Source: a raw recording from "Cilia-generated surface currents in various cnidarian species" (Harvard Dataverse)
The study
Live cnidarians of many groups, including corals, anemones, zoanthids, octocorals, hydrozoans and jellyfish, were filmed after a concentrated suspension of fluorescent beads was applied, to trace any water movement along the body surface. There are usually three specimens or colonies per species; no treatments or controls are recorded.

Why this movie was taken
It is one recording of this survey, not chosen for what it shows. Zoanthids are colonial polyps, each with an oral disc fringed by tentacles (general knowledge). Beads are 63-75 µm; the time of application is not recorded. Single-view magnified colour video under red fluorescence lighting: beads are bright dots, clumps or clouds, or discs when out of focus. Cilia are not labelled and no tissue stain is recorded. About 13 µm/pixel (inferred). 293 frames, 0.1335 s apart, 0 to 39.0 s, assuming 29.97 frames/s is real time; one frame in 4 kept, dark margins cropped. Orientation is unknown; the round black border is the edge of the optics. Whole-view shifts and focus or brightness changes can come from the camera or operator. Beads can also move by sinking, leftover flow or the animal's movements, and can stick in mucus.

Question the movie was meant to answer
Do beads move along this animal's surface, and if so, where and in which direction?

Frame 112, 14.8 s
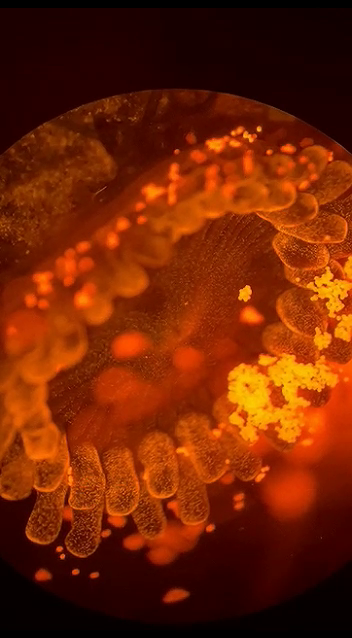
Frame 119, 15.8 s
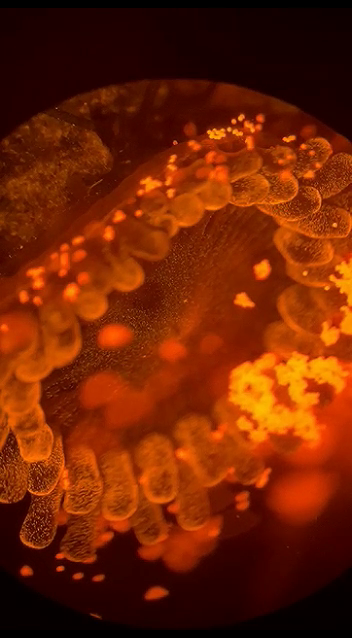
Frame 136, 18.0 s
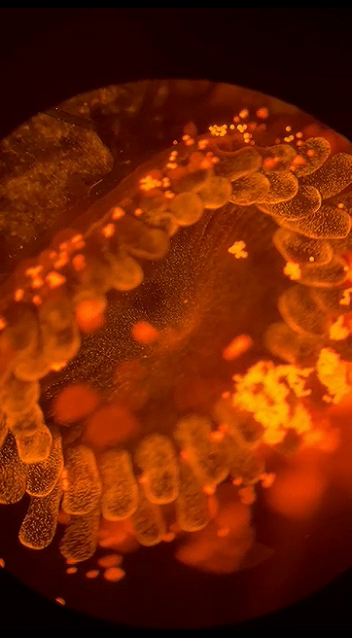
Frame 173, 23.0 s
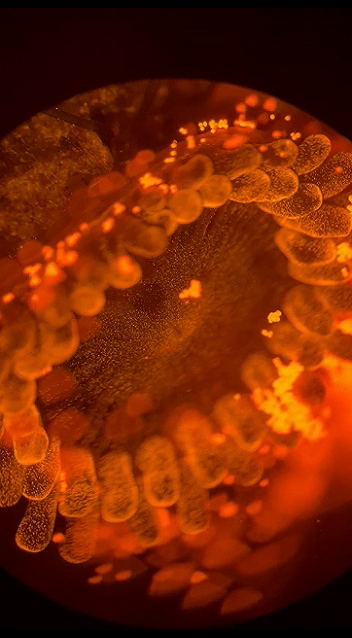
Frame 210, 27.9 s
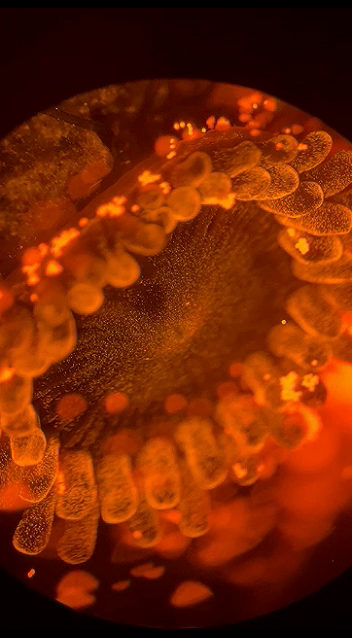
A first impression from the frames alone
Beads repeatedly drift inward over the disc, turn, and leave faster toward the rim. In the frames, two clumps, then a small cluster, then a lone bead enter from the crown, curve over the disc and head back outward, usually faster than they came in. Repetition over about 19 s argues against one chance eddy and suggests a standing flow with an outward layer near the tissue and slower inward water above. Cilia are known to drive vortices close to stony coral tissue. Whether this polyp makes a closed cell, which could recycle shed particles, is inference because bead heights are unknown and ambient drift contributes.

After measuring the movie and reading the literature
Drifting beads get swept outward over polyp disc
In one zoanthid polyp, four of six tracked bead objects that drifted in from the right curved back and left faster toward the tentacles, and two crossed over instead, which fits a one-way drift meeting an outward surface current better than a closed loop, though no test here proves the cause.

Three things needed to settle the cause are missing: bead height, a still-water or inert control, and ciliary arrest. None can be had from this dataset. Two checks went against a simple answer: drift outside the polyp does not match the drift over the disc, and splitting beads by size shows no layers.

What is seen is solid. Of six tracked objects entering over the disc from the right, four turn back in nested C-shaped paths and leave toward the upper-right crown; two cross over to the far side. All four turners peak faster on the way out: 0.27 to 0.42, 0.23 to 0.48, 0.30 to 0.50 and 0.30 to 0.36 mm/s. They slow again at the crown. Two of four have a clear inward leg, about -0.25 mm/s; the other two were first tracked near their turns. Rock and disc shifts stay under 3 px in frames 119-247, so the camera did not make the paths, although a tilted single view may distort them.

The disc surface carries beads outward. In frames 1-25, 98% of 250 tracks move away from the mouth, in line with the source paper's assignment of this species (PMC13111671). Spreading of freshly released beads could add to this, because application time is unknown.

The interpretation is split. An outward current that speeds drifting beads is supported. A standing loop with slower inflow above is not shown. Dim, blurred beads do not converge on the mouth: they drift leftward in all five sectors sampled, approaching on the right and leaving on the left, with a radial term of +0.02 (-0.00 to 0.04). The brightest third has +0.07 (0.04 to 0.11). Against a tidy two-layer picture, bright beads also move inward in the lower and right sectors (two or three tracks each), have the larger drift, and the middle third has a radial term of 0.00. Brightness is thus a poor guide to height.

My preferred reading, about 60%, is one-way drift meeting the outward current. A polyp-driven return flow remains at about 20%, partly because the drift has no demonstrated outside source and replacement water could descend unseen. Turns were found in none of three other movies, a weak negative given few drifting beads.

The nearest paper opened is the source itself, which reports outward Zoanthus currents and turning beads in Fungia. Ciliary vortices beneath overlying flow are known in Porites, with arrest controls (PMC7200650), and vortices in black corals (PMC13319206). What is left as new is a description from one polyp.

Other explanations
Polyp-driven return flow, open or closed cell (about 20%). For: replacement water must come from somewhere; repeated turns; 4 of 4 faster out; real inward legs in 2 of 4 turners; no matching drift outside the polyp, which favours a local source. Against: dim beads do not converge on the mouth; none of the left-side sectors shows inward motion; 2 of 6 cross over; 0 of 3 other movies show turns. Vertical descent would be invisible.
Sinking through an oblique view (about 8% as main cause). For: objects come in from the lower right in specimens 3 and 2 also. Against: outbound peaks of 0.36-0.50 mm/s exceed the paper's sedimentation limit of 1 cm/min, about 0.17 mm/s; clumps may sink faster.
Leftover flow or spreading of the released bead mass (about 8%). This could also give part of the early outward pattern, since application time is unknown. Against: outbound peaks recur over about 15 s (frames 118-230) and outward motion persists in the other movies; the paper says imaging began once water settled.
Tentacle, disc or camera movement (about 4%). Against: shifts under 3 px in frames 119-247.

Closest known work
Nearest: PMC13111671 (opened, in part), same species and dataset. Already there: outward disc currents in Zoanthus, turning beads in Fungia, mixed inward and outward regimes. Left as new: only a description of drifting beads turning outward or crossing over in one Zoanthus polyp.
PMC7200650 (opened, passages): vortices 200-500 um near Porites lutea tissue, absent on ciliary arrest, with parallel flow above. Differs: stony coral, side view, smaller vortices, arrest control.
PMC13319206 (opened, passages): vortices on black coral polyps, faster next to ciliated tissue. Differs: antipatharians, resolved flow field.
PMC12377810 (not opened; title and abstract opening only): inflow toward pulsating corals, muscle driven.

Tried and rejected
Camera jump or splice as cause: rejected. Drift outside the polyp: does not match in the main movie; leftward in specimen 3 (6 of 6) and the specimen 2 Imaris take (9 of 9). Blob size as height proxy: no layer difference. Full tracking of other movies gave no output; replaced by a lighter one. Provisional mouth point replaced by the visible slit near (183,335), set by eye, as was the disc outline. Literature searches found nothing closer.
Could projection, averaging or excerpting have made it? The turns are visible in raw frames, so averaging did not make them. One in four frames kept still follows slow objects. A single tilted view can turn a rise, fall or vertical loop into a flat C-shape and alter apparent speed, so the in-plane reading and the faster exit may partly be projection. Time-coded maximum images were used only for display. Track fragments joined by eye are T65/T85 and T37/T76.

